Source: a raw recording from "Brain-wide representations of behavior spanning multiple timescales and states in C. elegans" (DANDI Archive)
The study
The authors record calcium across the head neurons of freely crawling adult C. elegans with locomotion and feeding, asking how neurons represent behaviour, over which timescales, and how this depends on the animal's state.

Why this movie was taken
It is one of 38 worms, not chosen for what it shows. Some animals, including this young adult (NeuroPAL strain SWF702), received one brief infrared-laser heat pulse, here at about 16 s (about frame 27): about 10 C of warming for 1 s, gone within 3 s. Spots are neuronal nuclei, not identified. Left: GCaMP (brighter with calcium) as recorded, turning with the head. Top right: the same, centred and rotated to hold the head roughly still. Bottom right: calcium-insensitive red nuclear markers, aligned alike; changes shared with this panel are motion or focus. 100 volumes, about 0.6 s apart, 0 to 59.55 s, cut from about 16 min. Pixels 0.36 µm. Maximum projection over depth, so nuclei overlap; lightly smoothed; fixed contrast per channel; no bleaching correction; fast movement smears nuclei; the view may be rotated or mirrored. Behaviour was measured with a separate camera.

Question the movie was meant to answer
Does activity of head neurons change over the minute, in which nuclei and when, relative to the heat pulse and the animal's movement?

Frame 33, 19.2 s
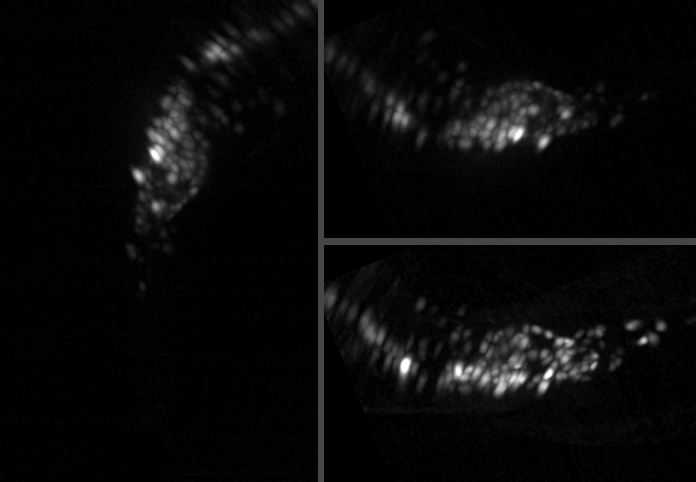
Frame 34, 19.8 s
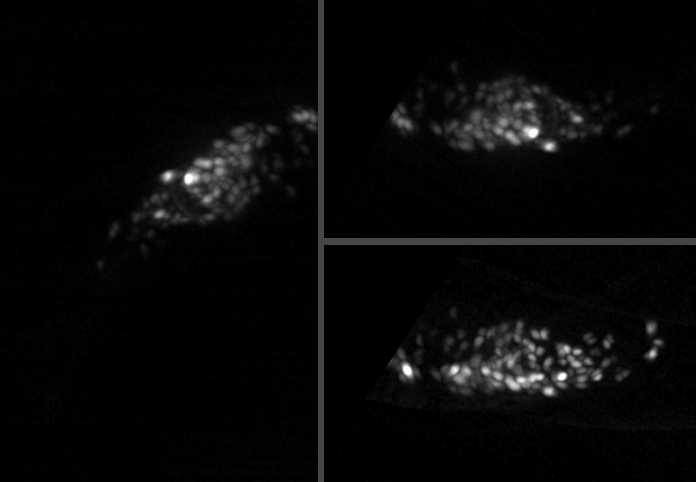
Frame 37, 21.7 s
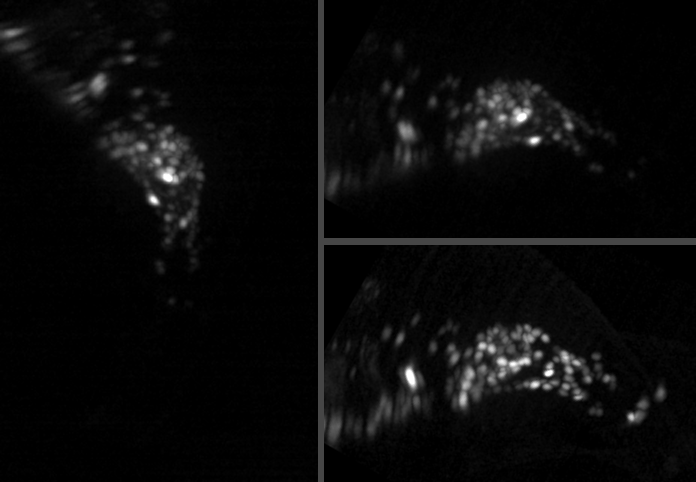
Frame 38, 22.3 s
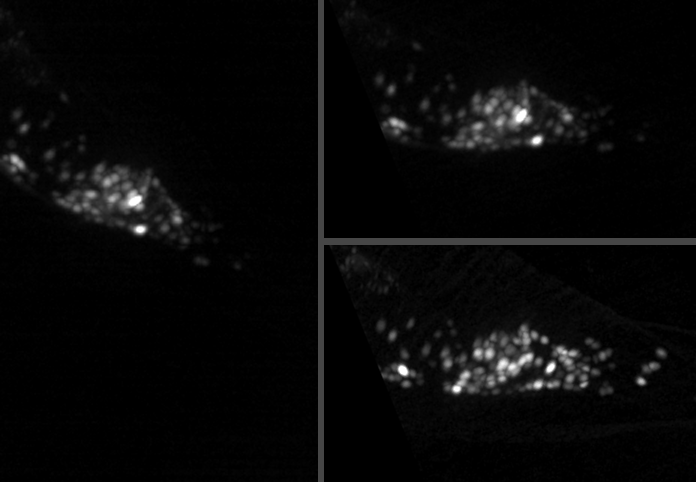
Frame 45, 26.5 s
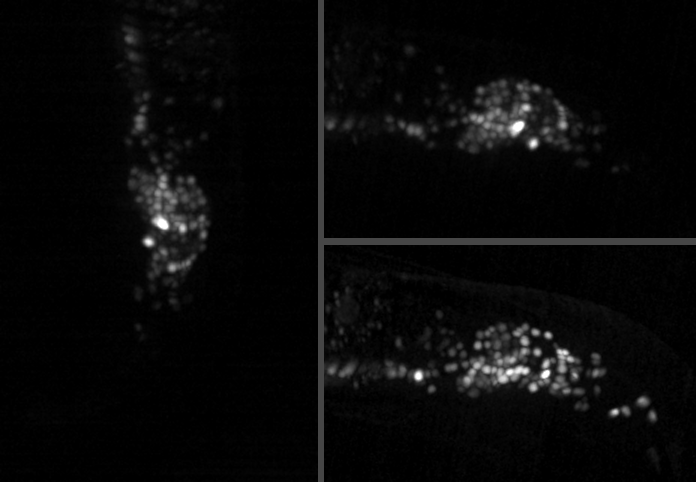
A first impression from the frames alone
A mid-cluster signal switched on around the heat-evoked reversal outlasts every later forward run. Seen: a mid-cluster spot dominates GCaMP from about 19 s and remains the brightest to the end of the movie, about 43 s after the pulse. It weakens only partly during the forward runs near 30-36 s and 44-51 s. In the seconds before the pulse (11-15 s) no cell there leads. Red is not comparably dominant. The front-edge cell, by contrast, fades with each forward run. Inference: besides direction of travel, part of this spot may carry a longer state such as post-noxious arousal, or a slowly decaying trace of recent reversals topped up by each new one. The display ceiling hides its early course.

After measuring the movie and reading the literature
Slow reversal-linked signal, not switched on by heat
A bright spot in the worm's head that seemed to switch on at the heat pulse was already bright and fading beforehand; it rises with backward crawling and fades slowly in forward runs, and similarly placed spots do so in other worms, including one never heated, so no lasting effect of heat needs to be assumed.

What cannot be tested comes first. This clip holds no spontaneous reversal of matched length before the heat, the depth is projected away, the brightest stretch is clipped, and the cells are unnamed. So the cause of the signal is inferred.

The first reader saw a mid-cluster spot take the lead around the heat-evoked reversal and keep it. The later part is real: it is the brightest GCaMP peak in 99% of usable frames after 19 s, with red at the same place not following it. The same tracking sees the front-edge cell fade and a rear cell change oppositely.

'Switched on' is wrong. The spot stood at 1182 raw units in the first frame and faded to about 830 over 16 s of forward crawling before any heat (25 raw/s, red flat). A rear, forward-active cell near the ceiling kept it from first place.

Does it fade more slowly after heat? The evidence is mixed. At matched raw levels, 3 of 3 later runs fall like the start of the movie (18-25 against 22.5 raw/s). Over whole runs, two of three fall more slowly (10 and 15 raw/s), as clipping would produce, and red-normalised slopes are too noisy to decide. The later runs are also short, 5 to 11 s. A leaky trace of reversals fits the minute, heat alone does not, and adding heat gains nothing; none of 19 shifted reversal sequences fits as well.

Of five other movies, two show the pattern clearly. In unheated 16049363 the spot falls in both unclipped forward runs and rises in both long reversals, though two clipped runs show little fall. In heated 16049379 it falls in 3 of 3 forward runs and rises in 3 of 3 reversals, the first begun 6 s before the pulse, and ends below its level before that reversal (531 against 602). These spots lead in only 52% and 40% of frames. Two movies are too clipped or poorly tracked, with one short forward run in 16049362 going the other way; one was not tracked.

I conclude (about 75%) that this is a reversal-active neuron, or touching pair, with a slowly falling signal: the reader's second alternative. Projection and clipping contribute to the apparent persistence, and two stacked nuclei could mimic continuity. A small heat component remains possible (about 10%). The nearest paper I opened describes slow command states with AVA high in reversal; the source could not be read, and nothing new is demonstrated.

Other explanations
1. Small lasting heat component added to the reversal trace: about 12%. For: whole-run and red-normalised decay look slower after heat; clipping hides 20-30 s. Against: no gain in fit; matched raw levels fall alike in 3 of 3 runs; full return in the second heated worm (531, below 602 before its reversal).
2. Purely heat-induced persistent state: about 3%. Against: high at 0 s; heat-only fit poor.
3. Clipping and projection making the persistence: contributes, about 10% as the main cause. Clipping flattens 20-30 s; at least two touching nuclei overlap, so one may have been bright before heat and the other after. Offsets agree within 1 px, which does not separate nuclei stacked in depth.
4. Focus, motion, bleaching: under 3%. Red does not follow; bleaching cannot rise again; other cells change oppositely.

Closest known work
Nearest that I opened: PMC7014571 (passages), slow forward/reverse command cycle across brain and motor circuits, with AVA high in reversal and falling at its end. Same: slow reversal-locked signal. Differs: no heat, mostly immobilised imaging. I did not find in the passages read a decay lasting tens of seconds into forward runs.
PMC13277833 (opened): ADA, AVH, PVQ integrate aversive stimuli; repeatedly driving AIB, AVA or RIM did not produce the lasting speeding. Differs: stimulus-locked integration.
PMC9882198 (opened): cites the source's variable-timescale model. PMC13661047 (opened): AVA and RME clusters; no decay result in the passages found.
PMC10836760: source, tried, not open. PMC8139836 and PMC7100941: abstracts only.
Left as new: nothing demonstrated; only the untested small heat component.

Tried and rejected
Three non-rigid registrations smeared nuclei or misplaced the spot; replaced by landmark-relative peak tracking checked on overlays. A ring around the peak mixes in neighbours; it fell 669 to 386 in the first forward run, about its pre-pulse 398, so not relied on. Frame-window slopes 57-64 and 78-86 had 4 unclipped points (+2.3 and -26.8 raw/s) and were replaced by matched levels, a level cut that itself selects the unclipped part of each run. Peak tracking takes the brightest point in a window, so in 16049379, 16049363, 16049362 and 16049389 (vertical offset SD 4-6 px) it may hop between nuclei. My first report claimed equal decay and repeats in 5 of 5; both are narrowed here.

